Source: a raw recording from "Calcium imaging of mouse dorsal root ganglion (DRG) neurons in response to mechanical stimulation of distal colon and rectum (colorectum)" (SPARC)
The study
The authors image dorsal root ganglia (DRGs) still connected to the mouse colorectum ex vivo, in warm Krebs solution, to characterise how colorectal sensory neurons respond to mechanical and chemical stimuli and which ganglia they lie in.

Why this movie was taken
It is one of many recordings across spinal levels, ganglion layers and stimuli, not chosen for what it shows. It films an L1 DRG in widefield; VGLUT2 sensory neurons express the calcium sensor GCaMP6f (brighter when calcium rises). The stimulus, read from the file name, is fluid flow along the colorectal lining (mucosal shear); onset is not recorded. Only a small share of a ganglion's neurons serve the colon. Top: fluorescence as deposited, reduced in size. Bottom: the same field, aligned, showing each spot's rise over baseline relative to its surroundings (black none, white 4%), lightly smoothed. The bottom panel hides field-wide changes; focus shifts, movement or debris can light it up, and rings or crescents are probably dust. 175 frames, 0 to 34.8 s, one in 12 of 2100 kept, so brief events can be missed. Scale not recorded; the record's pixel size and frame rate do not fit this file.

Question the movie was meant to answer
Does calcium change in any neurons of this ganglion during the recording, and if so, where and when?

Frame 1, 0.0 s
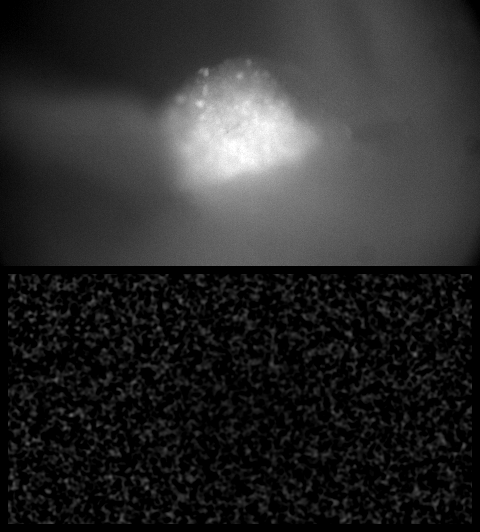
The ganglion holds the cell bodies of L1 sensory neurons, each sending one branch to the periphery and one to the spinal cord; the dim, blurred band leaving one end is probably its root or nerve trunk. The colon-serving minority has endings in the gut wall, where shear along the lining could open mechanically gated channels. If the resulting depolarisation reaches threshold, spikes travel along the axon, and those that invade the soma open voltage-gated calcium channels. GCaMP6f then brightens within tens to hundreds of milliseconds and dims more slowly as calcium is pumped out or stored. The experiment therefore asks which somata report shear at distant endings; in a zymosan-group mouse, those endings may be sensitised.

At this moment the ganglion appears quiet. VGLUT2 neurons merge into a bright mass because widefield collects light from overlapping layers, while a few round somata stand out along one margin. Their steady brightness probably reflects high GCaMP6f expression, resting calcium or a superficial position, and does not itself show firing. The rise-over-baseline map has only faint speckle, as strong outside the ganglion as within it, so no neuron shows a distinguishable calcium rise yet. Whether flow has begun is unknown.

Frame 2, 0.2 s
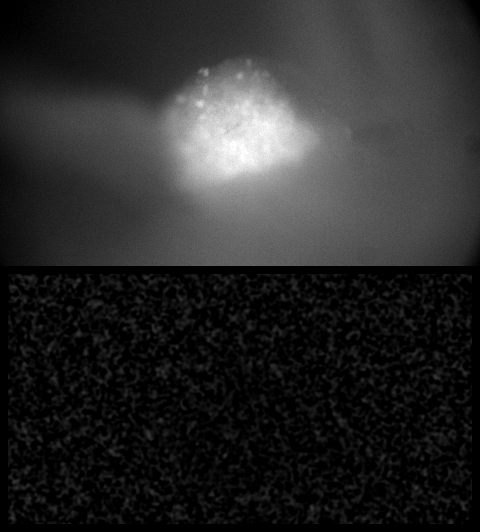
The ganglion's neurons remain quiet over these 0.2 s: no soma shows a calcium rise that stands out from the background. The faint patches in the rise-over-baseline map have rearranged rather than persisted, and they are no stronger over the ganglion than over the surrounding bath. A GCaMP6f transient from a burst of spikes would probably fill a whole soma and outlast this interval as calcium is cleared, so patches that shift this quickly are better explained by camera noise. The bright marginal somata also keep their brightness, which fits the earlier reading that they differ in expression, resting calcium or depth rather than in ongoing firing.

This silence does not show that the neurons are insensitive to shear. Flow may not have started, few L1 neurons serve the colon, and a single spike, or a response in a deep soma, could be too small to detect here.

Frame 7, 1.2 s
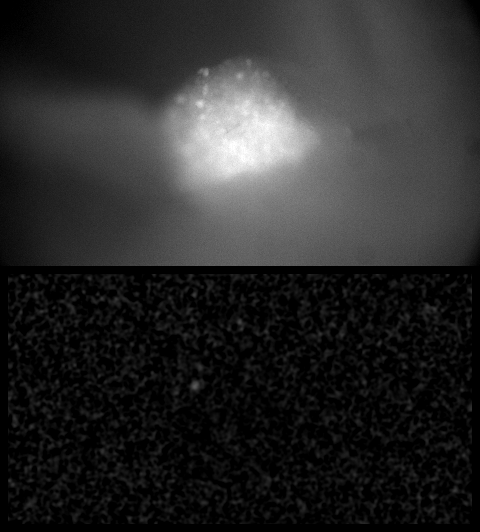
A single neuron near the ganglion's margin, close to the brightest somata on the root side, is probably starting a calcium rise. A compact, filled patch about the size of a soma emerges there at about 1.0 s and strengthens in the same place by 1.2 s, to roughly 1–1.5% over baseline, while the speckle elsewhere keeps rearranging. This persistence and growth fit spikes invading the soma, with calcium entering faster than it is cleared. The true change in the cell is probably larger, because out-of-focus light from overlapping neurons dilutes it, and the neuron is hard to pick out in raw fluorescence.

A fainter patch by the neighbouring bright soma is too close to noise to call. A small local shift of tissue remains possible, so a slow decay in place would strengthen the calcium reading. With flow onset unknown, shear-evoked and spontaneous firing cannot be separated, nor is this neuron shown to serve the colon.

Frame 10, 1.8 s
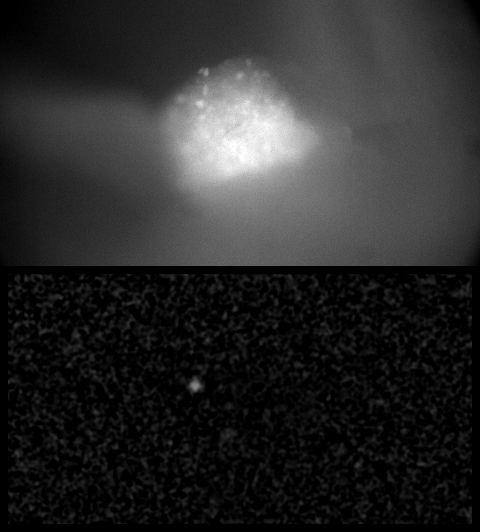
The same marginal neuron keeps accumulating calcium: its rise climbs in each sampled frame from about 1.5% to about 2%, filling a soma-sized patch that stays in place. A single spike would probably give a GCaMP6f signal that peaks within about a tenth of a second and then falls. A climb lasting most of a second, if the labelled times hold, therefore suggests repeated spikes invading the soma, each adding calcium before the last load is cleared. Release from internal stores could add to it. The climb is gradual, so firing is probably sustained rather than one brief volley.

The patch's wider skirt is probably scattered light from this cell, not recruited neighbours. The faint signal by the adjacent bright soma has not persisted, so it was probably noise. A dim patch in the ganglion's bright mass, on the side away from this neuron, has no onset: it has stood at a similar few tenths of a percent since the start, so it does not report a new event. One active neuron among many silent ones fits sparse colonic input, but spontaneous firing would look the same.

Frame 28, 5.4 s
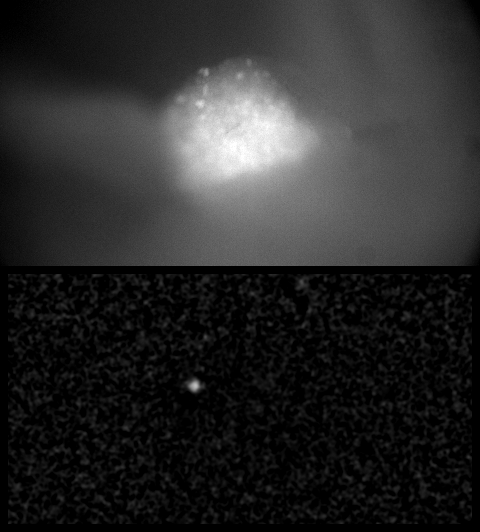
The active marginal neuron now holds its calcium high. The rise slows after about 2.4 s and then fluctuates between about 2.3 and 2.8% over baseline through 5.4 s. GCaMP6f would probably fade within a second or so of a brief volley, so this plateau suggests that calcium entry, probably from continued spiking, roughly balances pumping and storage. In a similar preparation, single spikes could be told apart at up to 4 Hz and merged into a raised level at 8 Hz (PMC6513768); the sampling and smoothing here cannot separate spikes. Prolonged store release or slow clearance could also contribute. If flow is on, the pattern would suit a slowly adapting afferent, but ongoing spontaneous firing remains possible. The ganglion shifts too little for movement to explain so large a rise.

A second site may have become weakly active: a broad, faint patch appears from about 3.4 s in the part of the ganglion toward the end opposite the root, reaches about 0.7% near 4.2 s and weakens by 5.4 s. Its breadth suggests a soma below the focal plane. The dim patch on the far side of the bright mass, noted at 1.8 s, lingers without a clear onset. A faint signal at a bright soma pair farther along the margin is near noise, and slight movement of such bright cells could produce it.

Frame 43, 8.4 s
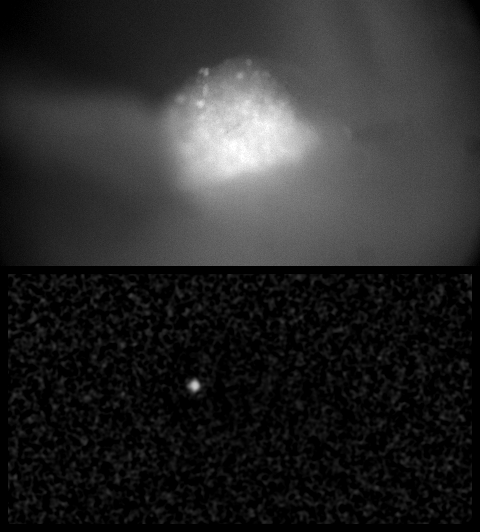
A second neuron, deeper in the ganglion toward the end opposite the root, is probably active while the marginal neuron holds its plateau. Its faint, broad patch, already raised near 4.2 s, weakens at 5.4 s, strengthens again at the same site to about 0.8% at 6.2–6.4 s, and declines until it is lost in the speckle by about 8.2 s. This repeat in one place, the strongest signal in the bright mass during this interval, makes noise unlikely. The two humps fit two volleys of spikes, or one uneven bout, with the calcium only partly cleared between them. Dimness and breadth suggest a soma below the focal plane, whose true change would be larger than it appears. At under 1% the event remains probable rather than certain, and a slow change of focus could contribute.

The marginal neuron has not begun a clear recovery: its rise creeps up to slightly over 3% near 8.0 s. Calcium entry or store release must still match or slightly exceed clearance, which favours continued firing over a slow decay from an early burst. The two cells overlap in time but follow different courses, so they probably do not share one movement artefact.

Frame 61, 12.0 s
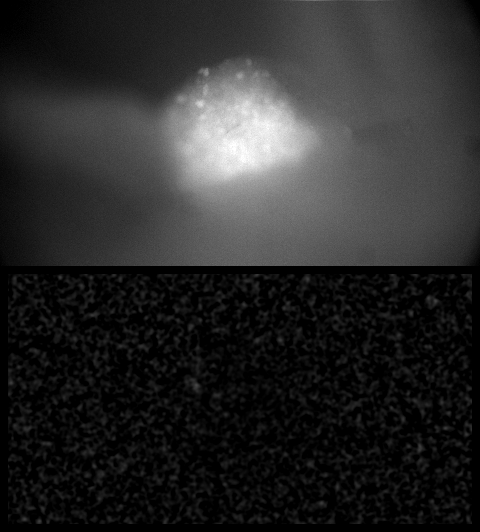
The active marginal neuron is now recovering, as calcium clearance outpaces entry. Its rise stays near 3% until about 9.0 s, then falls steadily in the same soma-sized spot, to about 2.4% by 9.8 s, half its peak by 10.8 s and roughly 1% at 12.0 s, barely above the speckle. This decay in place completes the shape of a genuine calcium transient lasting about 10 s and leaves little room for a lasting tissue shift.

The fall takes some 3 s, longer than GCaMP6f alone would need to dim after an abrupt stop. Firing therefore probably tapered off, or this soma was slow to clear its load. In other work on sensory neurons, pumps in the endoplasmic reticulum and cell membrane do most of the clearing, and mitochondria and sodium–calcium exchange matter more after large loads (PMC6709205). The end of flow, adaptation of a shear-sensitive ending or the close of a spontaneous bout would all fit.

The deeper neuron that was weakly active earlier gives no new peak, and no other neuron takes over.

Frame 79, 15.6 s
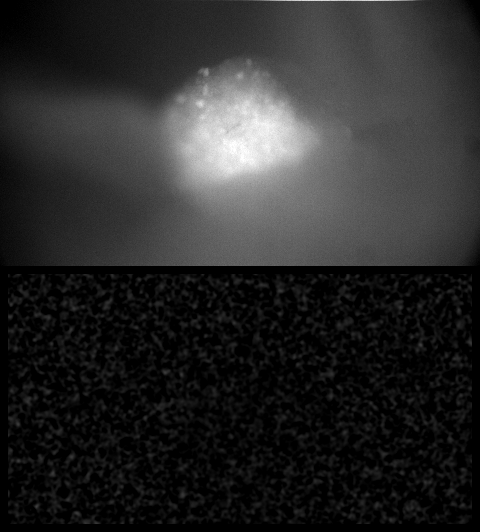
The marginal neuron has cleared its main calcium load, then probably flickers once, weakly. Its patch is only a trace at 12.6 s and cannot be told from the speckle by 13.2 s. Pumps and exchangers in the membrane, with uptake into stores, have probably removed most of the calcium. A faint patch then builds at exactly the same site from about 14.6 s, reaches about 0.7–0.8% near 15.0 s and is gone by 15.6 s. It persists longer than speckle and is stronger than comparable parts of the ganglion over a similar time, so a few spikes in the same soma are a reasonable, though not secure, reading.

The return to baseline completes the main transient, with about 2 s of rise, a long plateau and roughly 3–4 s of fall. It also shows that the cell was not lastingly overloaded. A weak after-discharge from a responding ending and the edge of a spontaneous bout would look alike here. No other neuron shows a sustained rise.

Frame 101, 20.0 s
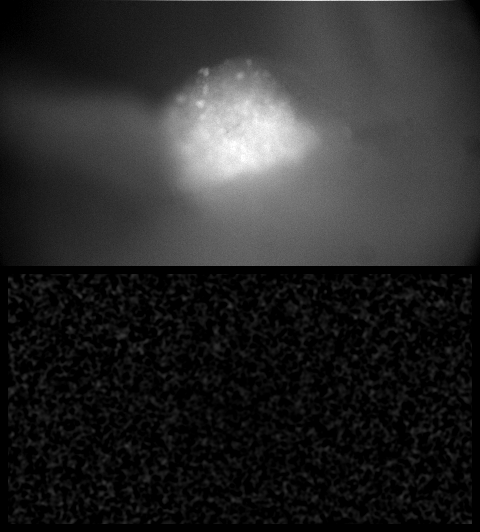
The ganglion stays quiet from 15.6 to 20.0 s: the marginal neuron remains near its resting calcium, and no other soma shows a rise that persists in one place. The map holds only shifting speckle, somewhat weaker over the bright ganglion than over the bath, so a rise like the earlier 3% plateau would have stood out. Single spikes, or a weak volley in a deep soma, could still be missed.

About 7 s have now passed since the marginal neuron's main signal was lost, interrupted only by the faint flicker near 15.0 s, with no second large bout. Its clearance therefore seems complete and stable, and the cell is probably firing rarely or not at all. This argues against rapidly repeating spontaneous bouts, but not against infrequent ones. Ended flow, or an adapted ending under continuing flow, would be just as silent. The deeper neuron shows no new rise either.

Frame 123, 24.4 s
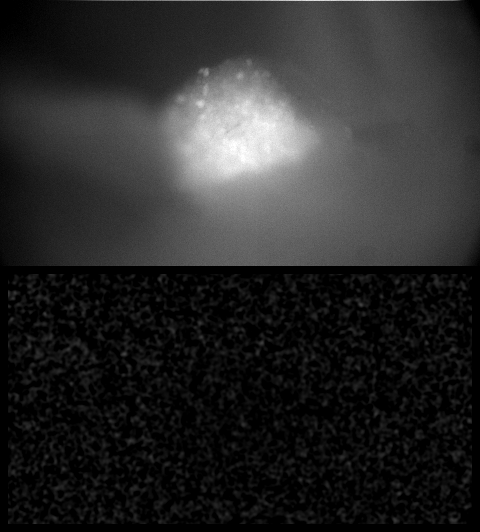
The ganglion remains quiet from 20.0 to 24.4 s: the marginal neuron stays near its resting calcium, and neither the deeper neuron's site nor any other soma shows a rise that lasts between frames. A faint, diffuse lift over the presumed root at 24.4 s is no stronger than the speckle and appears only in that frame. Slight movement or noise explains it better than axonal calcium, which would be very hard to detect in such a blurred trunk.

The marginal neuron has now been quiet for about 9 s since its faint flicker, and for about 11 s since its main transient was lost. If its activity was spontaneous, large bouts must be separated by at least this long, or it was a lone event. A single response to shear that has ended or adapted fits equally well, and without the flow timing the silence cannot decide between them. Isolated spikes could still go unseen.

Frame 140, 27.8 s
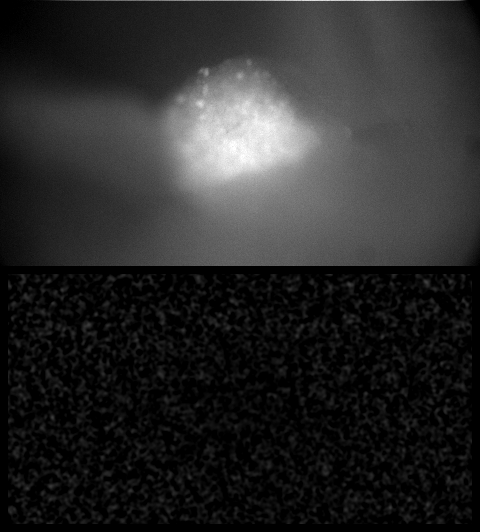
The marginal neuron next to the brightest somata has a further, much briefer calcium transient. The patch is centred on the earlier active soma to within a small fraction of a cell's width, so it is almost certainly the same neuron, unless another lies directly above or below it. It appears at 25.6 s, peaks near 1.3% over baseline at 26.2–26.4 s, weakens after 26.6 s and is gone by 27.2 s. This fits a short volley of spikes, with too little calcium entry to build the earlier 3% plateau.

The quick recovery suggests that the earlier 3 s fall reflected tapering firing or a larger load, possibly mitochondrial, rather than inherently slow clearance. Renewed activity after some 10 s of quiet makes a lone event less likely and favours intermittent firing, whether spontaneous or driven by fluctuating flow or gut movement. No other neuron joins in.

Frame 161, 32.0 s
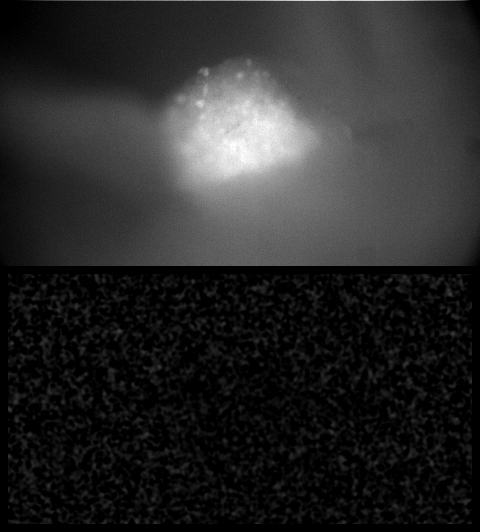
A different neuron, near the middle of the ganglion's bright mass and well away from the marginal cell, probably has a brief calcium transient. A compact patch about the size of a soma is absent at 28.4 s, emerges at 29.0 s, peaks at the same spot near 1.2% over baseline at 29.6 s, and is lost by 30.6 s. Persistence in one place where speckle is weakest favours calcium over noise. The time course fits a short volley of spikes, cleared within about a second. Dense overlapping fluorescence there would dilute the signal, so the change in the cell itself may be much larger.

The marginal neuron shows no renewed rise, so the two cells are not active together here. Staggered, short events fit independent spontaneous firing, or endings meeting local forces at different times; the unknown flow timing leaves this open. The patch lies several somata from the deeper neuron active between about 3.4 and 7.8 s, so it is a separate cell. By 32.0 s the ganglion is quiet again.

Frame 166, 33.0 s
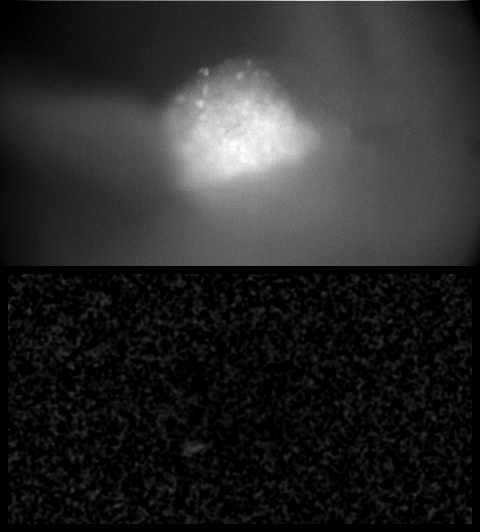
Another site, at the root-side corner of the ganglion on the margin opposite the bright somata, is probably starting a calcium rise. A patch is hardly distinguishable there at 32.6 s, stands out at 32.8 s and is broader at 33.0 s, at a little under 1% over baseline. Growth in one place fits a neuron beginning to fire, with calcium entering its soma faster than it is cleared. The patch covers about twice the area of the central neuron's at its peak, which suggests a soma below the focal plane, or two adjacent cells.

The patch is elongated roughly along the ganglion's lower edge, but the tissue hardly shifts at this time and the blurred fluorescence there changes too gradually for such a shift to produce this rise. A local change of focus is harder to exclude, so a decay in place is still needed. The earlier marginal and central neurons stay quiet. If real, this is another cell active on its own, which fits staggered firing without showing whether shear drives it.

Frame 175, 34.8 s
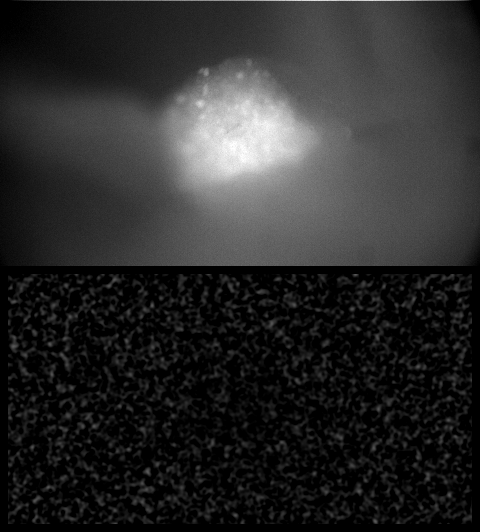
The root-side corner probably completes most of a short calcium transient, perhaps in two adjacent neurons. The patch stays over the same corner and remains broad, but its brightest part moves by about one soma: the part farther from the root peaks at 32.8–33.0 s and fades, while the part nearer the root peaks at about 1.1% between 33.4 and 34.0 s. The whole patch weakens by 34.4 s and cannot be found at 34.8 s. Two neighbouring somata firing slightly out of step would give this pattern; uneven blur over one deep soma could too. The rise and decay in place over about 2 s fit modest volleys of spikes followed by clearance, and argue against an edge shift, though a brief change of focus remains possible. Speckle is stronger across the whole field in the last frame, so a small calcium residue could be hidden.

The marginal and central neurons stay quiet. Over the recording, then, one marginal neuron gave a clear 10 s response, a possible flicker near 15.0 s and a second, brief transient, while a deeper neuron, the central neuron and the corner site were probably active once each. This sparse activity could be shear-evoked or spontaneous; without flow timing or colonic tracing, the movie cannot say.

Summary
This L1 ganglion holds sensory neuron somata whose distant endings, in a colon-serving minority, could be opened by mucosal shear. Spikes that reach a soma admit calcium, which GCaMP6f reports. Most of the ganglion showed no detectable change. One neuron beside the bright marginal somata began to rise at about 1.0 s, reached 2% by 1.8 s, climbed to about 3% and held there until about 9.0 s, then fell and was lost in the noise by about 13 s. Continued spiking probably balanced calcium clearance during the plateau, then tapered. A deeper neuron toward the end opposite the root was probably weakly active during that plateau, from about 3.4 to 7.8 s. The marginal site may have flickered near 15.0 s, and gave a transient lasting about 1.5 s that peaked at 26.2–26.4 s. A central neuron at 29.0–30.4 s and one or two cells at the root-side corner at 32.6–34.4 s probably followed, each near 1%. By 34.8 s no site stood out.

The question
Partly answered. Calcium clearly changes in one neuron at the root-side margin: its soma-sized patch is absent at 0.0 s, strong at 1.8 s, sustained near 2.5–3% at 5.4–9.0 s, half-decayed by 10.8 s and gone at 13.2 s. Its stationary rise, plateau and decay rule out dust, and the tissue shifts far too little to produce it. A repeat in the same soma peaking at 26.2–26.4 s is highly likely. Single transients at the central site (peak 29.6 s) and the corner (33.4–34.0 s) are probable, as is the fainter deep event (peaks near 4.2 and 6.3 s); all three are close to noise. The movie cannot say whether shear caused any of this, whether these cells serve the colon, or whether the silent neurons made smaller, deeper or briefer responses. Times rest on an uncertain frame rate: a similar preparation was filmed at 100 frames per second (PMC6513768), at which these 2100 frames would last only 21 s and every duration here would be about 40% shorter.

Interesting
1. The marginal neuron held calcium high for about 7 s and then took 3–4 s to recover. This could mean slowly adapting or ongoing firing, or calcium release from stores. The plateau is firm, its cause uncertain. Recording its spikes during timed flow steps, then blocking store release or mitochondrial uptake, would separate these.

2. The later transient at that site was weaker and cleared within about 1 s. It is centred on the same soma, so recovery may depend on calcium load or firing pattern rather than on the cell's identity. Confidence is moderate. Evoking counted spike trains in one identified soma would test this.

3. Apart from the weak deep event, the active sites took turns, and the bright somata beside the marginal neuron did not visibly join its long transient. In other work, chemically induced colitis in mice increased coupling mainly among the glia around DRG neurons, with direct coupling between neurons in about 12% of cells (PMC4602093); no such spread was detectable here. The corner, where two neighbouring spots may have peaked half a second or so apart, is the one place it might be sought. Confidence is low, because scattered light and noise could hide or mimic weak coupling. Full-rate confocal imaging of colon-traced neurons, with and without flow, zymosan and gap-junction blockers, could test it.

